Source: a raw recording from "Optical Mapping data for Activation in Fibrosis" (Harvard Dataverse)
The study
Voltage-dye optical mapping of electrical activation in paced goat atria from 7 animals (3 control, 4 with a history of persistent atrial fibrillation), each paced from four sites.

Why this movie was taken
It is one recording of that set, not chosen for what it shows. It views the epicardium of the left atrial roof of an isolated, perfused heart, after at least 6 months of induced persistent AF; any arrhythmia was shocked away before pacing. Dye di-4-ANEPPS; blebbistatin suppresses contraction. Pacing is from the 'left' electrode (appendage side, not necessarily screen left): an S1 train every 500-600 ms, then one premature S2. Stimulus instants are not given; the authors' analysis windows, from movie start, are 37-187 ms (last S1 beat) and 237-337 ms (S2 beat; listed coupling 160 ms, unverified). Left: raw fluorescence. Right: same field, -dF/F against the first 40 ms, black -0.5% to white 4.6%, brighter = depolarised, lightly smoothed. Dim areas are noisy; drift and motion are uncorrected. Field 17 x 17 mm; 500 frames, 1.98 ms each (6 camera frames averaged), excerpted from 5.013-6.003 s of an 8 s recording. Fixed contrast.

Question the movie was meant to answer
Where and when does this atrial surface depolarise and recover during the regular and premature paced beats?

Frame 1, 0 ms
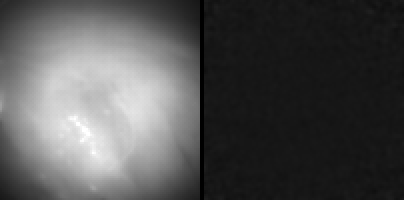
The atrial roof is a thin sheet of myocytes joined end to end by gap junctions, so a paced site excites its neighbours and a wave crosses the epicardium. In each cell, sodium current drives the upstroke, L-type calcium current helps sustain the plateau, and potassium currents, including IK1, restore and hold the resting potential. Di-4-ANEPPS in the cell membranes loses fluorescence on depolarisation, so the inverted signal tracks voltage, pooled over many cells in a thin surface layer. Blebbistatin blocks myosin, uncoupling most contraction from the electrical signal.

Months of AF are known to shorten atrial action potentials and refractoriness and to promote fibrosis, which separates muscle bundles and can slow or deflect conduction. The last S1 beat will probe conduction through well-recovered muscle; the premature S2 will probe it when sodium channels may be only partly recovered.

For now the muscle is probably in diastole, resting between beats: the voltage signal is uniformly near zero, with no front or patch of depolarised cells, including in the close-up. Because this frame belongs to its own 40 ms baseline, flatness alone cannot prove rest, but it fits a window just before the S1 beat. The uneven raw fluorescence reflects dye, lighting and surface shape, not voltage.

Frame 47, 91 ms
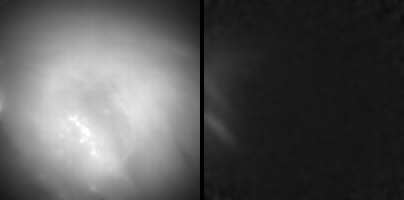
The last S1 beat is now reaching the mapped roof. Myocytes along one margin have begun to depolarise, while the rest of the sheet is still at rest. The voltage signal stayed flat through 75 ms, well past the baseline period, which strengthens the earlier reading of diastole. Activation then appeared at that margin by 91 ms, so the wave probably entered from tissue beyond the field, as expected if the electrode lies outside it.

The excited muscle forms an oblique streak about 4 mm long, with a fainter, roughly parallel one beside it and a diffuse weak patch further along the margin. Current probably runs ahead along muscle bundles, where end-to-end gap junctions favour fast conduction, and spreads more slowly between them. Fibrosis could exaggerate this separation, but normal fibre orientation could also produce it. The signal is only a small part of the display range, so these areas may be early in their upstroke, or only some of the pooled cells, perhaps deeper ones, have fired.

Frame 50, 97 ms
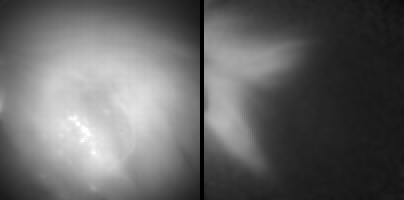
The S1 wave is sweeping into the roof along two diverging routes, leaving a wedge of muscle between them still largely at rest. The diffuse patch seen earlier has become one limb, now reaching about 9 mm into the field. The parallel streaks have merged into the other as the muscle between them depolarised, so any barrier there delayed the wave by only a few milliseconds. Half-depolarisation crosses the first 4 mm of the lower limb and the first 7 mm of the upper one within about 3 ms each, apparent speeds near 1.3 and above 2 m/s. That is fast for conduction along the surface, so the front is probably arriving at an angle, from depth or nearly broadside along the margin. The notch between the limbs filled more slowly, as expected if current must cross fibres there, although fibrosis or separate entry points could also shape it.

Muscle behind the tips kept depolarising throughout, supporting the earlier idea that its signal was still partial. A single myocyte's sodium-driven upstroke usually takes only a millisecond or two, so this 8-10 ms rise probably pools cells firing at slightly different times, including at different depths.

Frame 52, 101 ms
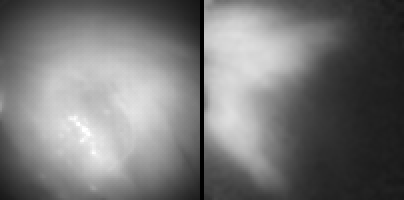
The S1 wave is now spreading sideways as well as forward, and the muscle it has already crossed is depolarising more fully. In 4 ms the two tips advanced about 2-3 mm. The upper limb has broadened into a sheet, recruiting muscle on both flanks.

The wedge is firing as well. Its signal is still weak, but half-depolarisation there trails the adjoining limb by only about 3-5 ms, so excitation is not held at the notch. The strong border mainly marks a step in signal size, perhaps because the wedge holds less active muscle in the sampled layer. On the lower limb's outer side, the weak signal beyond another sharp border rises almost together with the limb, at about 98 ms. That argues against slow transverse conduction or fibrosis holding the wave there. Poorly sampled tissue is more likely, or light scattered from the limb itself, since photons in myocardium carry voltage signal sideways (PMC6798176).

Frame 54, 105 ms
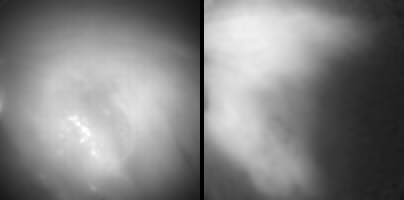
The S1 wave is now closing the wedge between its two limbs, so the separate routes are merging into one broad front. The upper limb's tip ran on about 2.5-3 mm in 4 ms (0.6-0.7 m/s), while the lower limb spread mainly inward, into the wedge. Half-depolarisation sweeps about 5 mm across the wedge in roughly 4 ms, above 1 m/s, too quick for simple cross-fibre spread from that limb. Excitation is probably also arriving from below, or crossing at an angle.

Muscle in the wedge rises about as sharply as the limbs but to a smaller signal, while the bright border behind it hardly shifts. That border is therefore a step in signal size rather than a stalled wavefront: fewer of the pooled cells may be active there, or scattered light and inactive tissue may dilute them. A small weak gap near the lower limb overlies surface glare, which dilutes the voltage signal, so it is not evidence of block. Behind the front, myocytes are still depolarising, with no recovery visible yet.

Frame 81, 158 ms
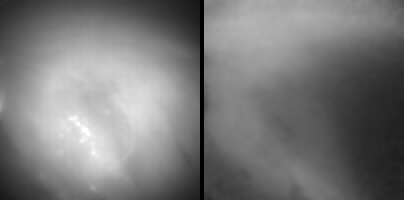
The S1 wave has finished its visible advance, and the excited muscle is now repolarising. By 115 ms the upper limb reached the far edge and the lower limb's wave had left the field. Signal then fell steadily with no flat plateau. By 158 ms the upper limb had lost about a third of its peak and the lower limb's entry end nearly half, so recovery is uneven. Outward potassium current must now exceed calcium entry. AF remodelling is not needed to explain this early decline: two control goats mapped the same way also lack a flat plateau and lose half their signal 62-84 ms after the upstroke, much as here.

The muscle between the limbs did activate with S1, reaching a signal about half as large as theirs and recovering at a similar pace. Beyond it lies a large area with good raw fluorescence, so dimness is not the reason for its weak response. It shows only a graded signal, at most about a tenth of the limbs', that starts rising with its neighbours but more slowly. Scattered light could produce this, as could a thin or deep muscle layer under scar or fat; local block of surface muscle is not excluded.

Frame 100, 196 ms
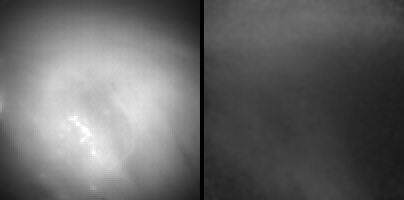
The S1-excited muscle is now well into repolarisation, with outward potassium current, including IK1 late in the process, returning its myocytes toward rest. The signal fades in place, with no recovery wave sweeping across. The lower limb is nearest baseline, with perhaps a fifth of its peak left, while the upper limb keeps about a third and stays brightest throughout. The upper limb reaches half-recovery around 178 ms, roughly 20 ms after the lower limb. The limbs activated only a few milliseconds apart, so action potentials are probably longer in the upper limb, although signals pooled from different depths, or drift, could exaggerate the difference.

The quiet region beyond the wedge stays near baseline, with no delayed activation, which argues against it merely conducting slowly.

Recovery is therefore uneven. Sodium channels become available again as cells repolarise, so the lower limb is probably regaining excitability first, and a premature S2 arriving soon could meet still partly refractory muscle in the upper limb.

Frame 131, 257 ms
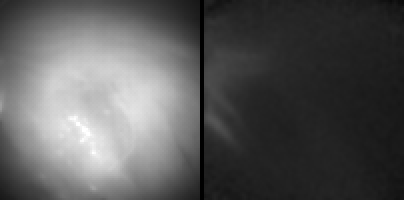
The premature S2 is now entering the roof, soon after the S1-excited muscle finished repolarising. The upper limb recovered last, as before, but it too had faded close to baseline by about 238 ms, roughly 140 ms after S1 reached it. The sheet stayed quiet through 247 ms. By 257 ms myocytes along the original entry margin are depolarising again, as two oblique parallel streaks about 3-4 mm long and a diffuse patch reaching about 5-6 mm in.

The pattern falls between the S1 stages seen at 91 and 97 ms, so the local beat-to-beat interval is roughly 160-165 ms. That fits the listed coupling and suggests little extra delay on the way here. The same streaks and gap recurring on both beats point to fixed muscle architecture or entry points, although this does not separate normal fibres from fibrosis.

The late recovery no longer blocks entry into the upper limb, weakening my concern about refractoriness there. Sodium channels may still be only partly available, so slowing or block further in remains possible.

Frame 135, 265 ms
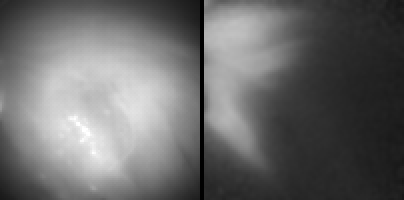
The premature S2 is now conducting into the roof along the same two limbs as S1, so the muscle there had recovered enough excitability to carry it. Half-depolarisation takes about 5 ms to cross the first 7 mm of the upper limb's original tongue, against 3 ms for S1, while the first part of the lower limb takes about as long as before. Incompletely recovered sodium channels could explain this modest slowing, although a changed angle of arrival could contribute.

The upper limb fills from two strands. Its original tongue leads, while muscle on its outer flank starts to depolarise by 259 ms, becomes strongest by 265 ms, and remains separated from the tongue by a weaker cleft toward their tips. That flank was probably excited from beyond the margin as well as sideways. The lower limb's streaks merge by 263 ms, so the gap again only briefly delays excitation.

The wedge remains largely unexcited, and the lower limb's outer border is again sharp, favouring fixed structure over refractoriness caused by prematurity for that border.

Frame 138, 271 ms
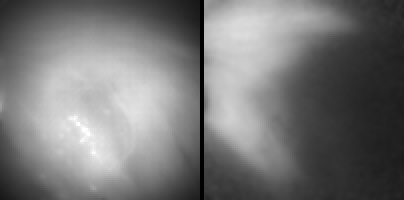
The premature S2 is now running fastest along the upper limb's outer flank, which has overtaken the original tongue and become the leading tip. Even so, it is slower than S1: half-depolarisation takes about 8 ms to cover the flank's first 8-9 mm, against 5 ms on the paced beat. That fits sodium channels only partly recovered, although the angle of entry also affects the apparent speed.

The cleft between strand and tongue filled by 271 ms, so whatever separates them delays excitation by only a few milliseconds. The lower limb's tip advanced about 3 mm and the limb widened inward, while its outer border again held still.

The wedge is now responding differently from S1. At the same stage of the paced beat its muscle had already reached most of its peak; here its signal is less than half as large, although the limbs beside it reach over four-fifths of their S1 signal. Muscle that S1 could excite is therefore firing only in part, which points to a functional limit exposed by prematurity, not fixed structure alone. The region beyond stays near baseline.

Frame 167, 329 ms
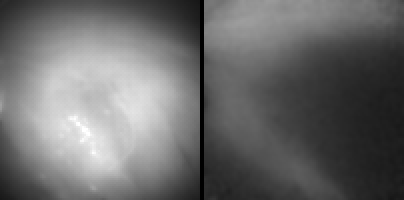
The premature S2 has crossed the roof along its main routes but largely failed between them, and the excited muscle is now repolarising as potassium currents outweigh inward calcium current. By 281 ms the flank had carried it to the far edge and the lower limb's wave was leaving the field, each about a fifth slower than S1. The limbs depolarised to about four-fifths of their S1 signal, but the wedge and the far end of the tongue to only about two-fifths, with no late front filling them. S1 had excited this muscle, so scar alone cannot explain the loss. Reduced sodium current crossing weak side-to-side connections is a likely cause, because the wedge's own S1 action potential was no longer than the flank's. In two control goats given a similarly early S2, signal size changed evenly across the roof. Functional block beside conducting muscle can start re-entry, as in human atrial flutter (PMC11604714).

The signal fell without a flat plateau and recovery keeps its S1 order: at 329 ms the lower limb retains roughly two-fifths to half of its peak, the tongue about half and the flank two-thirds. Within the lower limb, the entry end has faded more than the far end, which fired later. Half-recovery comes about 7-15 ms sooner after activation than in S1, as expected after a short interval. No wavefront has re-entered the field so far.

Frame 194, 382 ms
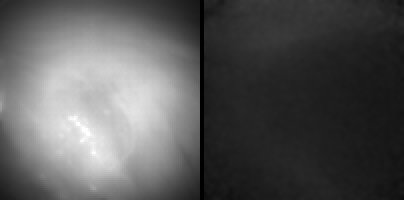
The S2-excited muscle is now almost fully repolarised, as potassium currents, with IK1 probably dominating late, bring its myocytes back to rest. The lower limb reaches near-baseline by about 372 ms and the upper limb keeps roughly a tenth of its peak at 382 ms, so the order of recovery matches S1.

The last residual signal lies away from the entry margin in both limbs: the entry ends fade first and downstream muscle follows. That refines my "fades in place" description, because recovery loosely follows activation order, on top of the longer action potentials probable in the upper limb. About 100 ms after activation, the upper limb retains perhaps a fifth to a quarter of its peak, against about a third after S1. This fits modest shortening after the short coupling interval, although drift could shift such small signals.

No new front appears, even as the muscle regains excitability, so S2 has not started re-entry visible in this field so far.

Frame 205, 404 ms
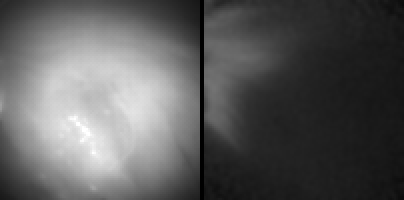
A third wave is now entering the roof, about 145 ms after S2 and on the heels of its recovery. The upper limb still held a trace of S2 signal away from the margin when the entry margin began to depolarise around 396-400 ms, so the muscle had very little time at rest. The protocol lists only one premature beat, so this is probably a response provoked by S2, such as re-entry around a circuit outside the field or ectopic firing. An unlisted extra stimulus cannot be excluded, because no stimulus times are given.

The wave uses the same entry margin, the oblique streak and both limbs, with the upper limb's outer flank joining by 404 ms. Arrival from the same side fits a source toward the pacing site or a shared inlet, and nothing shows a circuit within the field. Both tips advanced roughly 2 mm in 4 ms, about 0.5 m/s, perhaps slightly slower than S1, as partly recovered sodium channels could explain. My note that S2 started no visible re-entry held only to 382 ms.

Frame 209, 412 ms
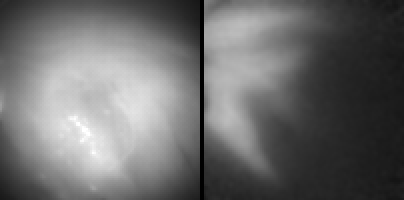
The third wave is propagating through the roof along the same two limbs, so their myocytes have recovered enough sodium current to conduct despite the very short rest. As in S2, the upper limb's outer flank has overtaken the original tongue, its tip advancing roughly 6 mm in 8 ms. Conduction is nevertheless slower than on the paced beat: half-depolarisation needs about 6 ms for the lower limb's first 4 mm, against 3 ms, and about 7 ms for the flank's first 7 mm, against 5 ms. Incomplete sodium channel recovery would slow both limbs in this way.

The cleft between flank and tongue is filling but still lags. From about 408 ms a weak oblique spur extends from the tongue into the wedge, roughly parallel to the lower limb, and by 412 ms the muscle around it is depolarising too. Wedge activation is thus patterned, perhaps following a separate, possibly deep, bundle. The lower limb's outer border stays sharp and the region beyond the wedge stays near baseline, favouring fixed structure in those two places. This repetition supports a shared inlet, but cannot distinguish re-entry from ectopic firing or an unlisted stimulus.

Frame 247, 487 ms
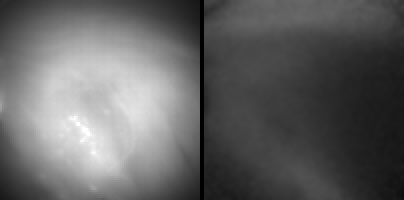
The third wave has crossed the roof and its muscle is repolarising, as potassium currents again overcome inward calcium current. By 424 ms the upper limb's outer flank had carried it almost to the far edge and the lower limb's wave was leaving the field. This early beat met no block along the main routes but was slowed: crossing took about 18 ms in the flank and 17 ms in the lower limb, against 13 and 11 ms for S1. The wedge depolarised more than it did after S2, though less than with S1, so its excitability changes from beat to beat and is not set by fixed structure alone.

The signal then fell without a flat plateau. By 487 ms the strongest remainder, roughly two-fifths to almost half of peak, lies along the upper limb's outer flank, while the original tongue has faded to about a third or less. This refines my earlier wording: on this beat, late recovery belongs to the flank strand rather than the whole upper limb. The lower limb's downstream end also lags, as after S2.

The region beyond the wedge remains near baseline. No fourth front has appeared, but a source repeating every 145 ms would not return until about 540-545 ms, so re-entry remains undecided.

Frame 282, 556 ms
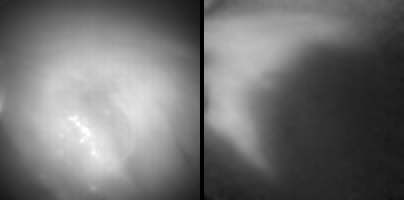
A fourth wave has entered the roof, so activity after S2 is repeating, which strengthens the case for re-entry or repetitive ectopic firing outside the field. The third beat's muscle had recovered close to baseline when the flank's outermost edge began to depolarise at about 519 ms. The main flank followed by 529-533 ms, some 125-130 ms after the third wave reached it.

The entry order has changed. The tongue and the lower limb's entry end fired together at about 546-549 ms, some 14-16 ms after the flank, where earlier beats reached all three within a few milliseconds. The lower entry end had recovered early, so local refractoriness is an unlikely cause. The source has probably shifted toward the flank, or the wave was delayed upstream; a fixed unlisted stimulus fits less easily.

Conduction is slower still. The flank's half-depolarisation covered about 10 mm in 14 ms but then slowed distally, where the upstroke is weak and diffuse. The lower tip advanced about 5 mm in 12 ms. By 556 ms the muscle between their entry ends has filled, but the wedge has barely responded, as with S2. The region beyond stays near baseline.

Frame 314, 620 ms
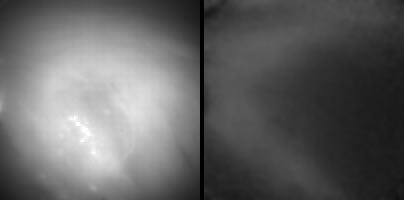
The fourth wave finished crossing the roof, and its muscle is now repolarising, with outward potassium current again exceeding inward calcium current. By 566 ms the upper limb had activated to the far edge, so the weak, diffuse tip I noted was not complete block. Crossing took about 25 ms in the flank and 18 ms in the lower limb, against 13 and 11 ms for S1. The wedge again depolarised only to roughly half its S1 signal or less, much as after S2.

Signal then fell without a flat plateau. Action potentials have shortened with the faster rhythm: half-recovery came about 61-65 ms after activation in the upper limb, near 598-608 ms, compared with 79-85 ms for S1. By 620 ms about a quarter to two-fifths of the upper limb's peak remains. The lower limb now retains nearly as much, so the recovery lag between limbs has narrowed. That is expected, because the lower limb fired about 15 ms later on this beat: its later start partly offsets its shorter action potentials.

The region beyond the wedge stayed near baseline. At 620 ms the flank's outermost edge has stopped fading and may be starting to rise, but no clear fifth front is visible yet.

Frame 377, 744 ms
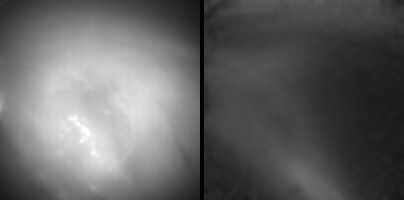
A fifth wave has crossed the roof, but its strands no longer fire together. It began at the flank's outermost edge by about 622-628 ms, little more than 100 ms after the fourth wave, while the flank kept some depolarisation and the tongue still held about a quarter to a third of its previous peak. The flank's half-depolarisation took about 43 ms to cross the field, against 13 ms for S1, and fell below 0.2 m/s near its middle. Incomplete sodium channel recovery probably slowed and shrank the flank's upstroke, and weak side-to-side coupling or refractoriness probably kept the tongue unexcited.

The lower limb's entry end began to depolarise at the original margin at about 667 ms, just before the tongue, and both were half-depolarised by 681 ms, about 40 ms after the flank. They were excited separately from it, probably through their own inlet. By 703 ms excitation had crossed the wedge and met the lower limb's front at its downstream end. The wedge responded more than with S2 or the fourth wave but less than with S1, so its failure is intermittent. The region beyond stayed near baseline.

Recovery follows the new timing: at 744 ms the lower limb's downstream end, which fired late, retains most signal. This dissociation resembles early fibrillatory conduction and favours self-generated activity, though re-entry itself is not visible.

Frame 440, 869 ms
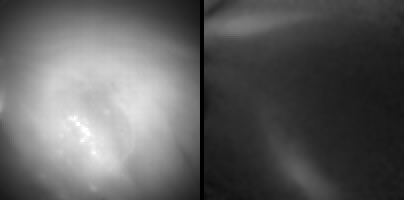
The roof is now in sustained rapid activation, with strands firing tens of milliseconds apart and one front dying out before another replaces it. A sixth wave reached the upper limb's flank by about 746-752 ms, some 110 ms after the fifth. The tongue and the lower limb's entry end followed only at about 778-790 ms. Their first rise lies at the original margin beside the lower limb, apart from the flank, so they probably have their own inlet instead of being fired across fibres by the upper limb.

The lower limb's front slowed and weakened over about 800-816 ms and failed before fully exciting the downstream end. Muscle ahead was probably still partly refractory, or too weakly coupled to be charged. From about 819 ms a second front started between tongue and lower limb, ran obliquely along the wedge side at about 0.35 m/s, and fired the downstream end by 845 ms, about 60 ms after the entry end. This is local block with late activation by another route, one ingredient of re-entry, although no closed circuit is visible.

By then a seventh wave was starting at the flank's outer edge, and at 869 ms it excites the flank while the downstream end still holds late sixth-wave signal. Upstrokes are only a third to a half of their S1 size and start before recovery is complete. The region beyond stays near baseline.

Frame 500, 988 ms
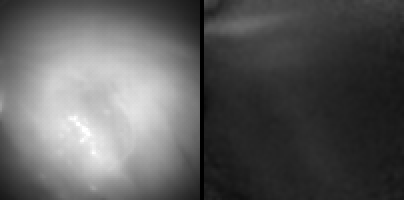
The rapid rhythm continues: the seventh wave has crossed the roof in separate strands and an eighth is entering the upper limb's outer flank, about 120 ms later. By 889 ms the flank had carried the seventh wave to the far edge, while the lower limb lit first as a thin strand along its outer border, across a gap of largely unexcited tongue. That limb again used an inlet of its own.

The tongue fired only at about 899 ms, nearly 40 ms after the flank, apparently from the lower limb's side of the margin. This is the same lag as in the fifth and sixth waves, so a line of block or very weak coupling now separates flank from tongue. A spur then ran from the tongue deep into the wedge by about 930 ms, leaving a weak strip beside the lower limb. The strip matches the muscle that the sixth wave's late front excited at about 820-850 ms: almost none of it fired again when the seventh wave passed 50 ms later. Refractoriness therefore explains the strip better than poor bundle connections alone, and the wave had to go around it.

By 968 ms the lower limb is mostly repolarised, but the tongue still holds about a third to two-fifths of its seventh-wave peak and the flank never returns fully to rest, so excitation spans nearly the whole cycle. That is compatible with re-entry but does not show it; the driver probably lies outside the field or deeper. The region beyond stays near baseline.

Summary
Atrial myocytes, coupled by gap junctions, carry each excitation as a wave. Sodium current drives depolarisation, and potassium currents restore rest. The last S1 entered along one margin by about 89 ms, ran through two diverging limbs and the wedge between them, and crossed the field by about 115 ms, at apparent speeds near 1 m/s that its angle of arrival may inflate. Its action potentials showed no flat plateau and had ended by about 238 ms; control goats mapped the same way have the same shape and a similar duration. The premature S2 entered by 251-257 ms and used the same limbs about a fifth more slowly, but depolarised the wedge to only about two-fifths of its S1 signal. It recovered almost fully by 382 ms.

Further waves then reached the flank from about 396-400, 519, 622, 741, 845 and 976 ms. Conduction slowed beat by beat: crossing the flank took 13 ms for S1, 16, 18 and 25 ms for the next three waves, and about 40 ms for the fifth and sixth. From the fifth, flank and tongue fired about 40 ms apart, and the flank started each beat incompletely repolarised. During the sixth, the lower limb's front died out and another route excited its far end late; that muscle was then refractory to the seventh. The waves are probably self-generated, by re-entry or ectopic firing outside the field, but neither is visible. A region beyond the wedge showed at most about a tenth of the limbs' signal.

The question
The movie answers this partly. During S1, activation began at the entry margin (about 89 ms), passed both limbs and the wedge (94-105 ms) and reached the far edge by 115 ms. Half-recovery came near 162-175 ms in the lower limb and 175-182 ms in the upper. S2 repeated the main routes: entry by 251-257 ms, spread at 259-274 ms, crossing by 281 ms, then recovery with the lower limb again first and action potentials roughly 10 ms shorter. It did not repeat the wedge's activation. Main routes and order are clear. Exact recovery times are limited by drift, and the region beyond the wedge remains uncertain. Stimulus times are missing, so capture and delay from the electrode cannot be measured.

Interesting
First, S2 excited the wedge and the tongue's far end to only about 0.4 of their S1 signal, while the limbs kept 0.8; two control goats with similarly early beats changed evenly. A run of unlisted waves at roughly 105-145 ms intervals follows here and in neither control. Functional block may have helped S2 induce tachyarrhythmia. I am sure of the signal loss and the waves, less sure that one caused the other. The stimulus log and full 8 s recording would exclude extra pacing; wider epicardial and endocardial mapping could find the driver.

Second, flank and tongue fire within a few milliseconds of each other up to the third wave, about 14 ms apart in the fourth and about 40 ms apart in the fifth to seventh. Fast rates may expose weak coupling, or the waves may enter by separate inlets. The dissociation is clear, its cause uncertain. Pacing both strands across several intervals, then staining collagen and connexins there, would separate these.

Third, muscle excited late by the sixth wave (about 820-850 ms) almost entirely failed to fire with the seventh, which ran around it. This is the clearest sign of refractoriness steering a wave here. Beyond the wedge, by contrast, the faint signal on every beat could be scattered light or muscle under scar or fat. Contact electrograms, local pacing and matched histology would test whether living myocytes there can fire.

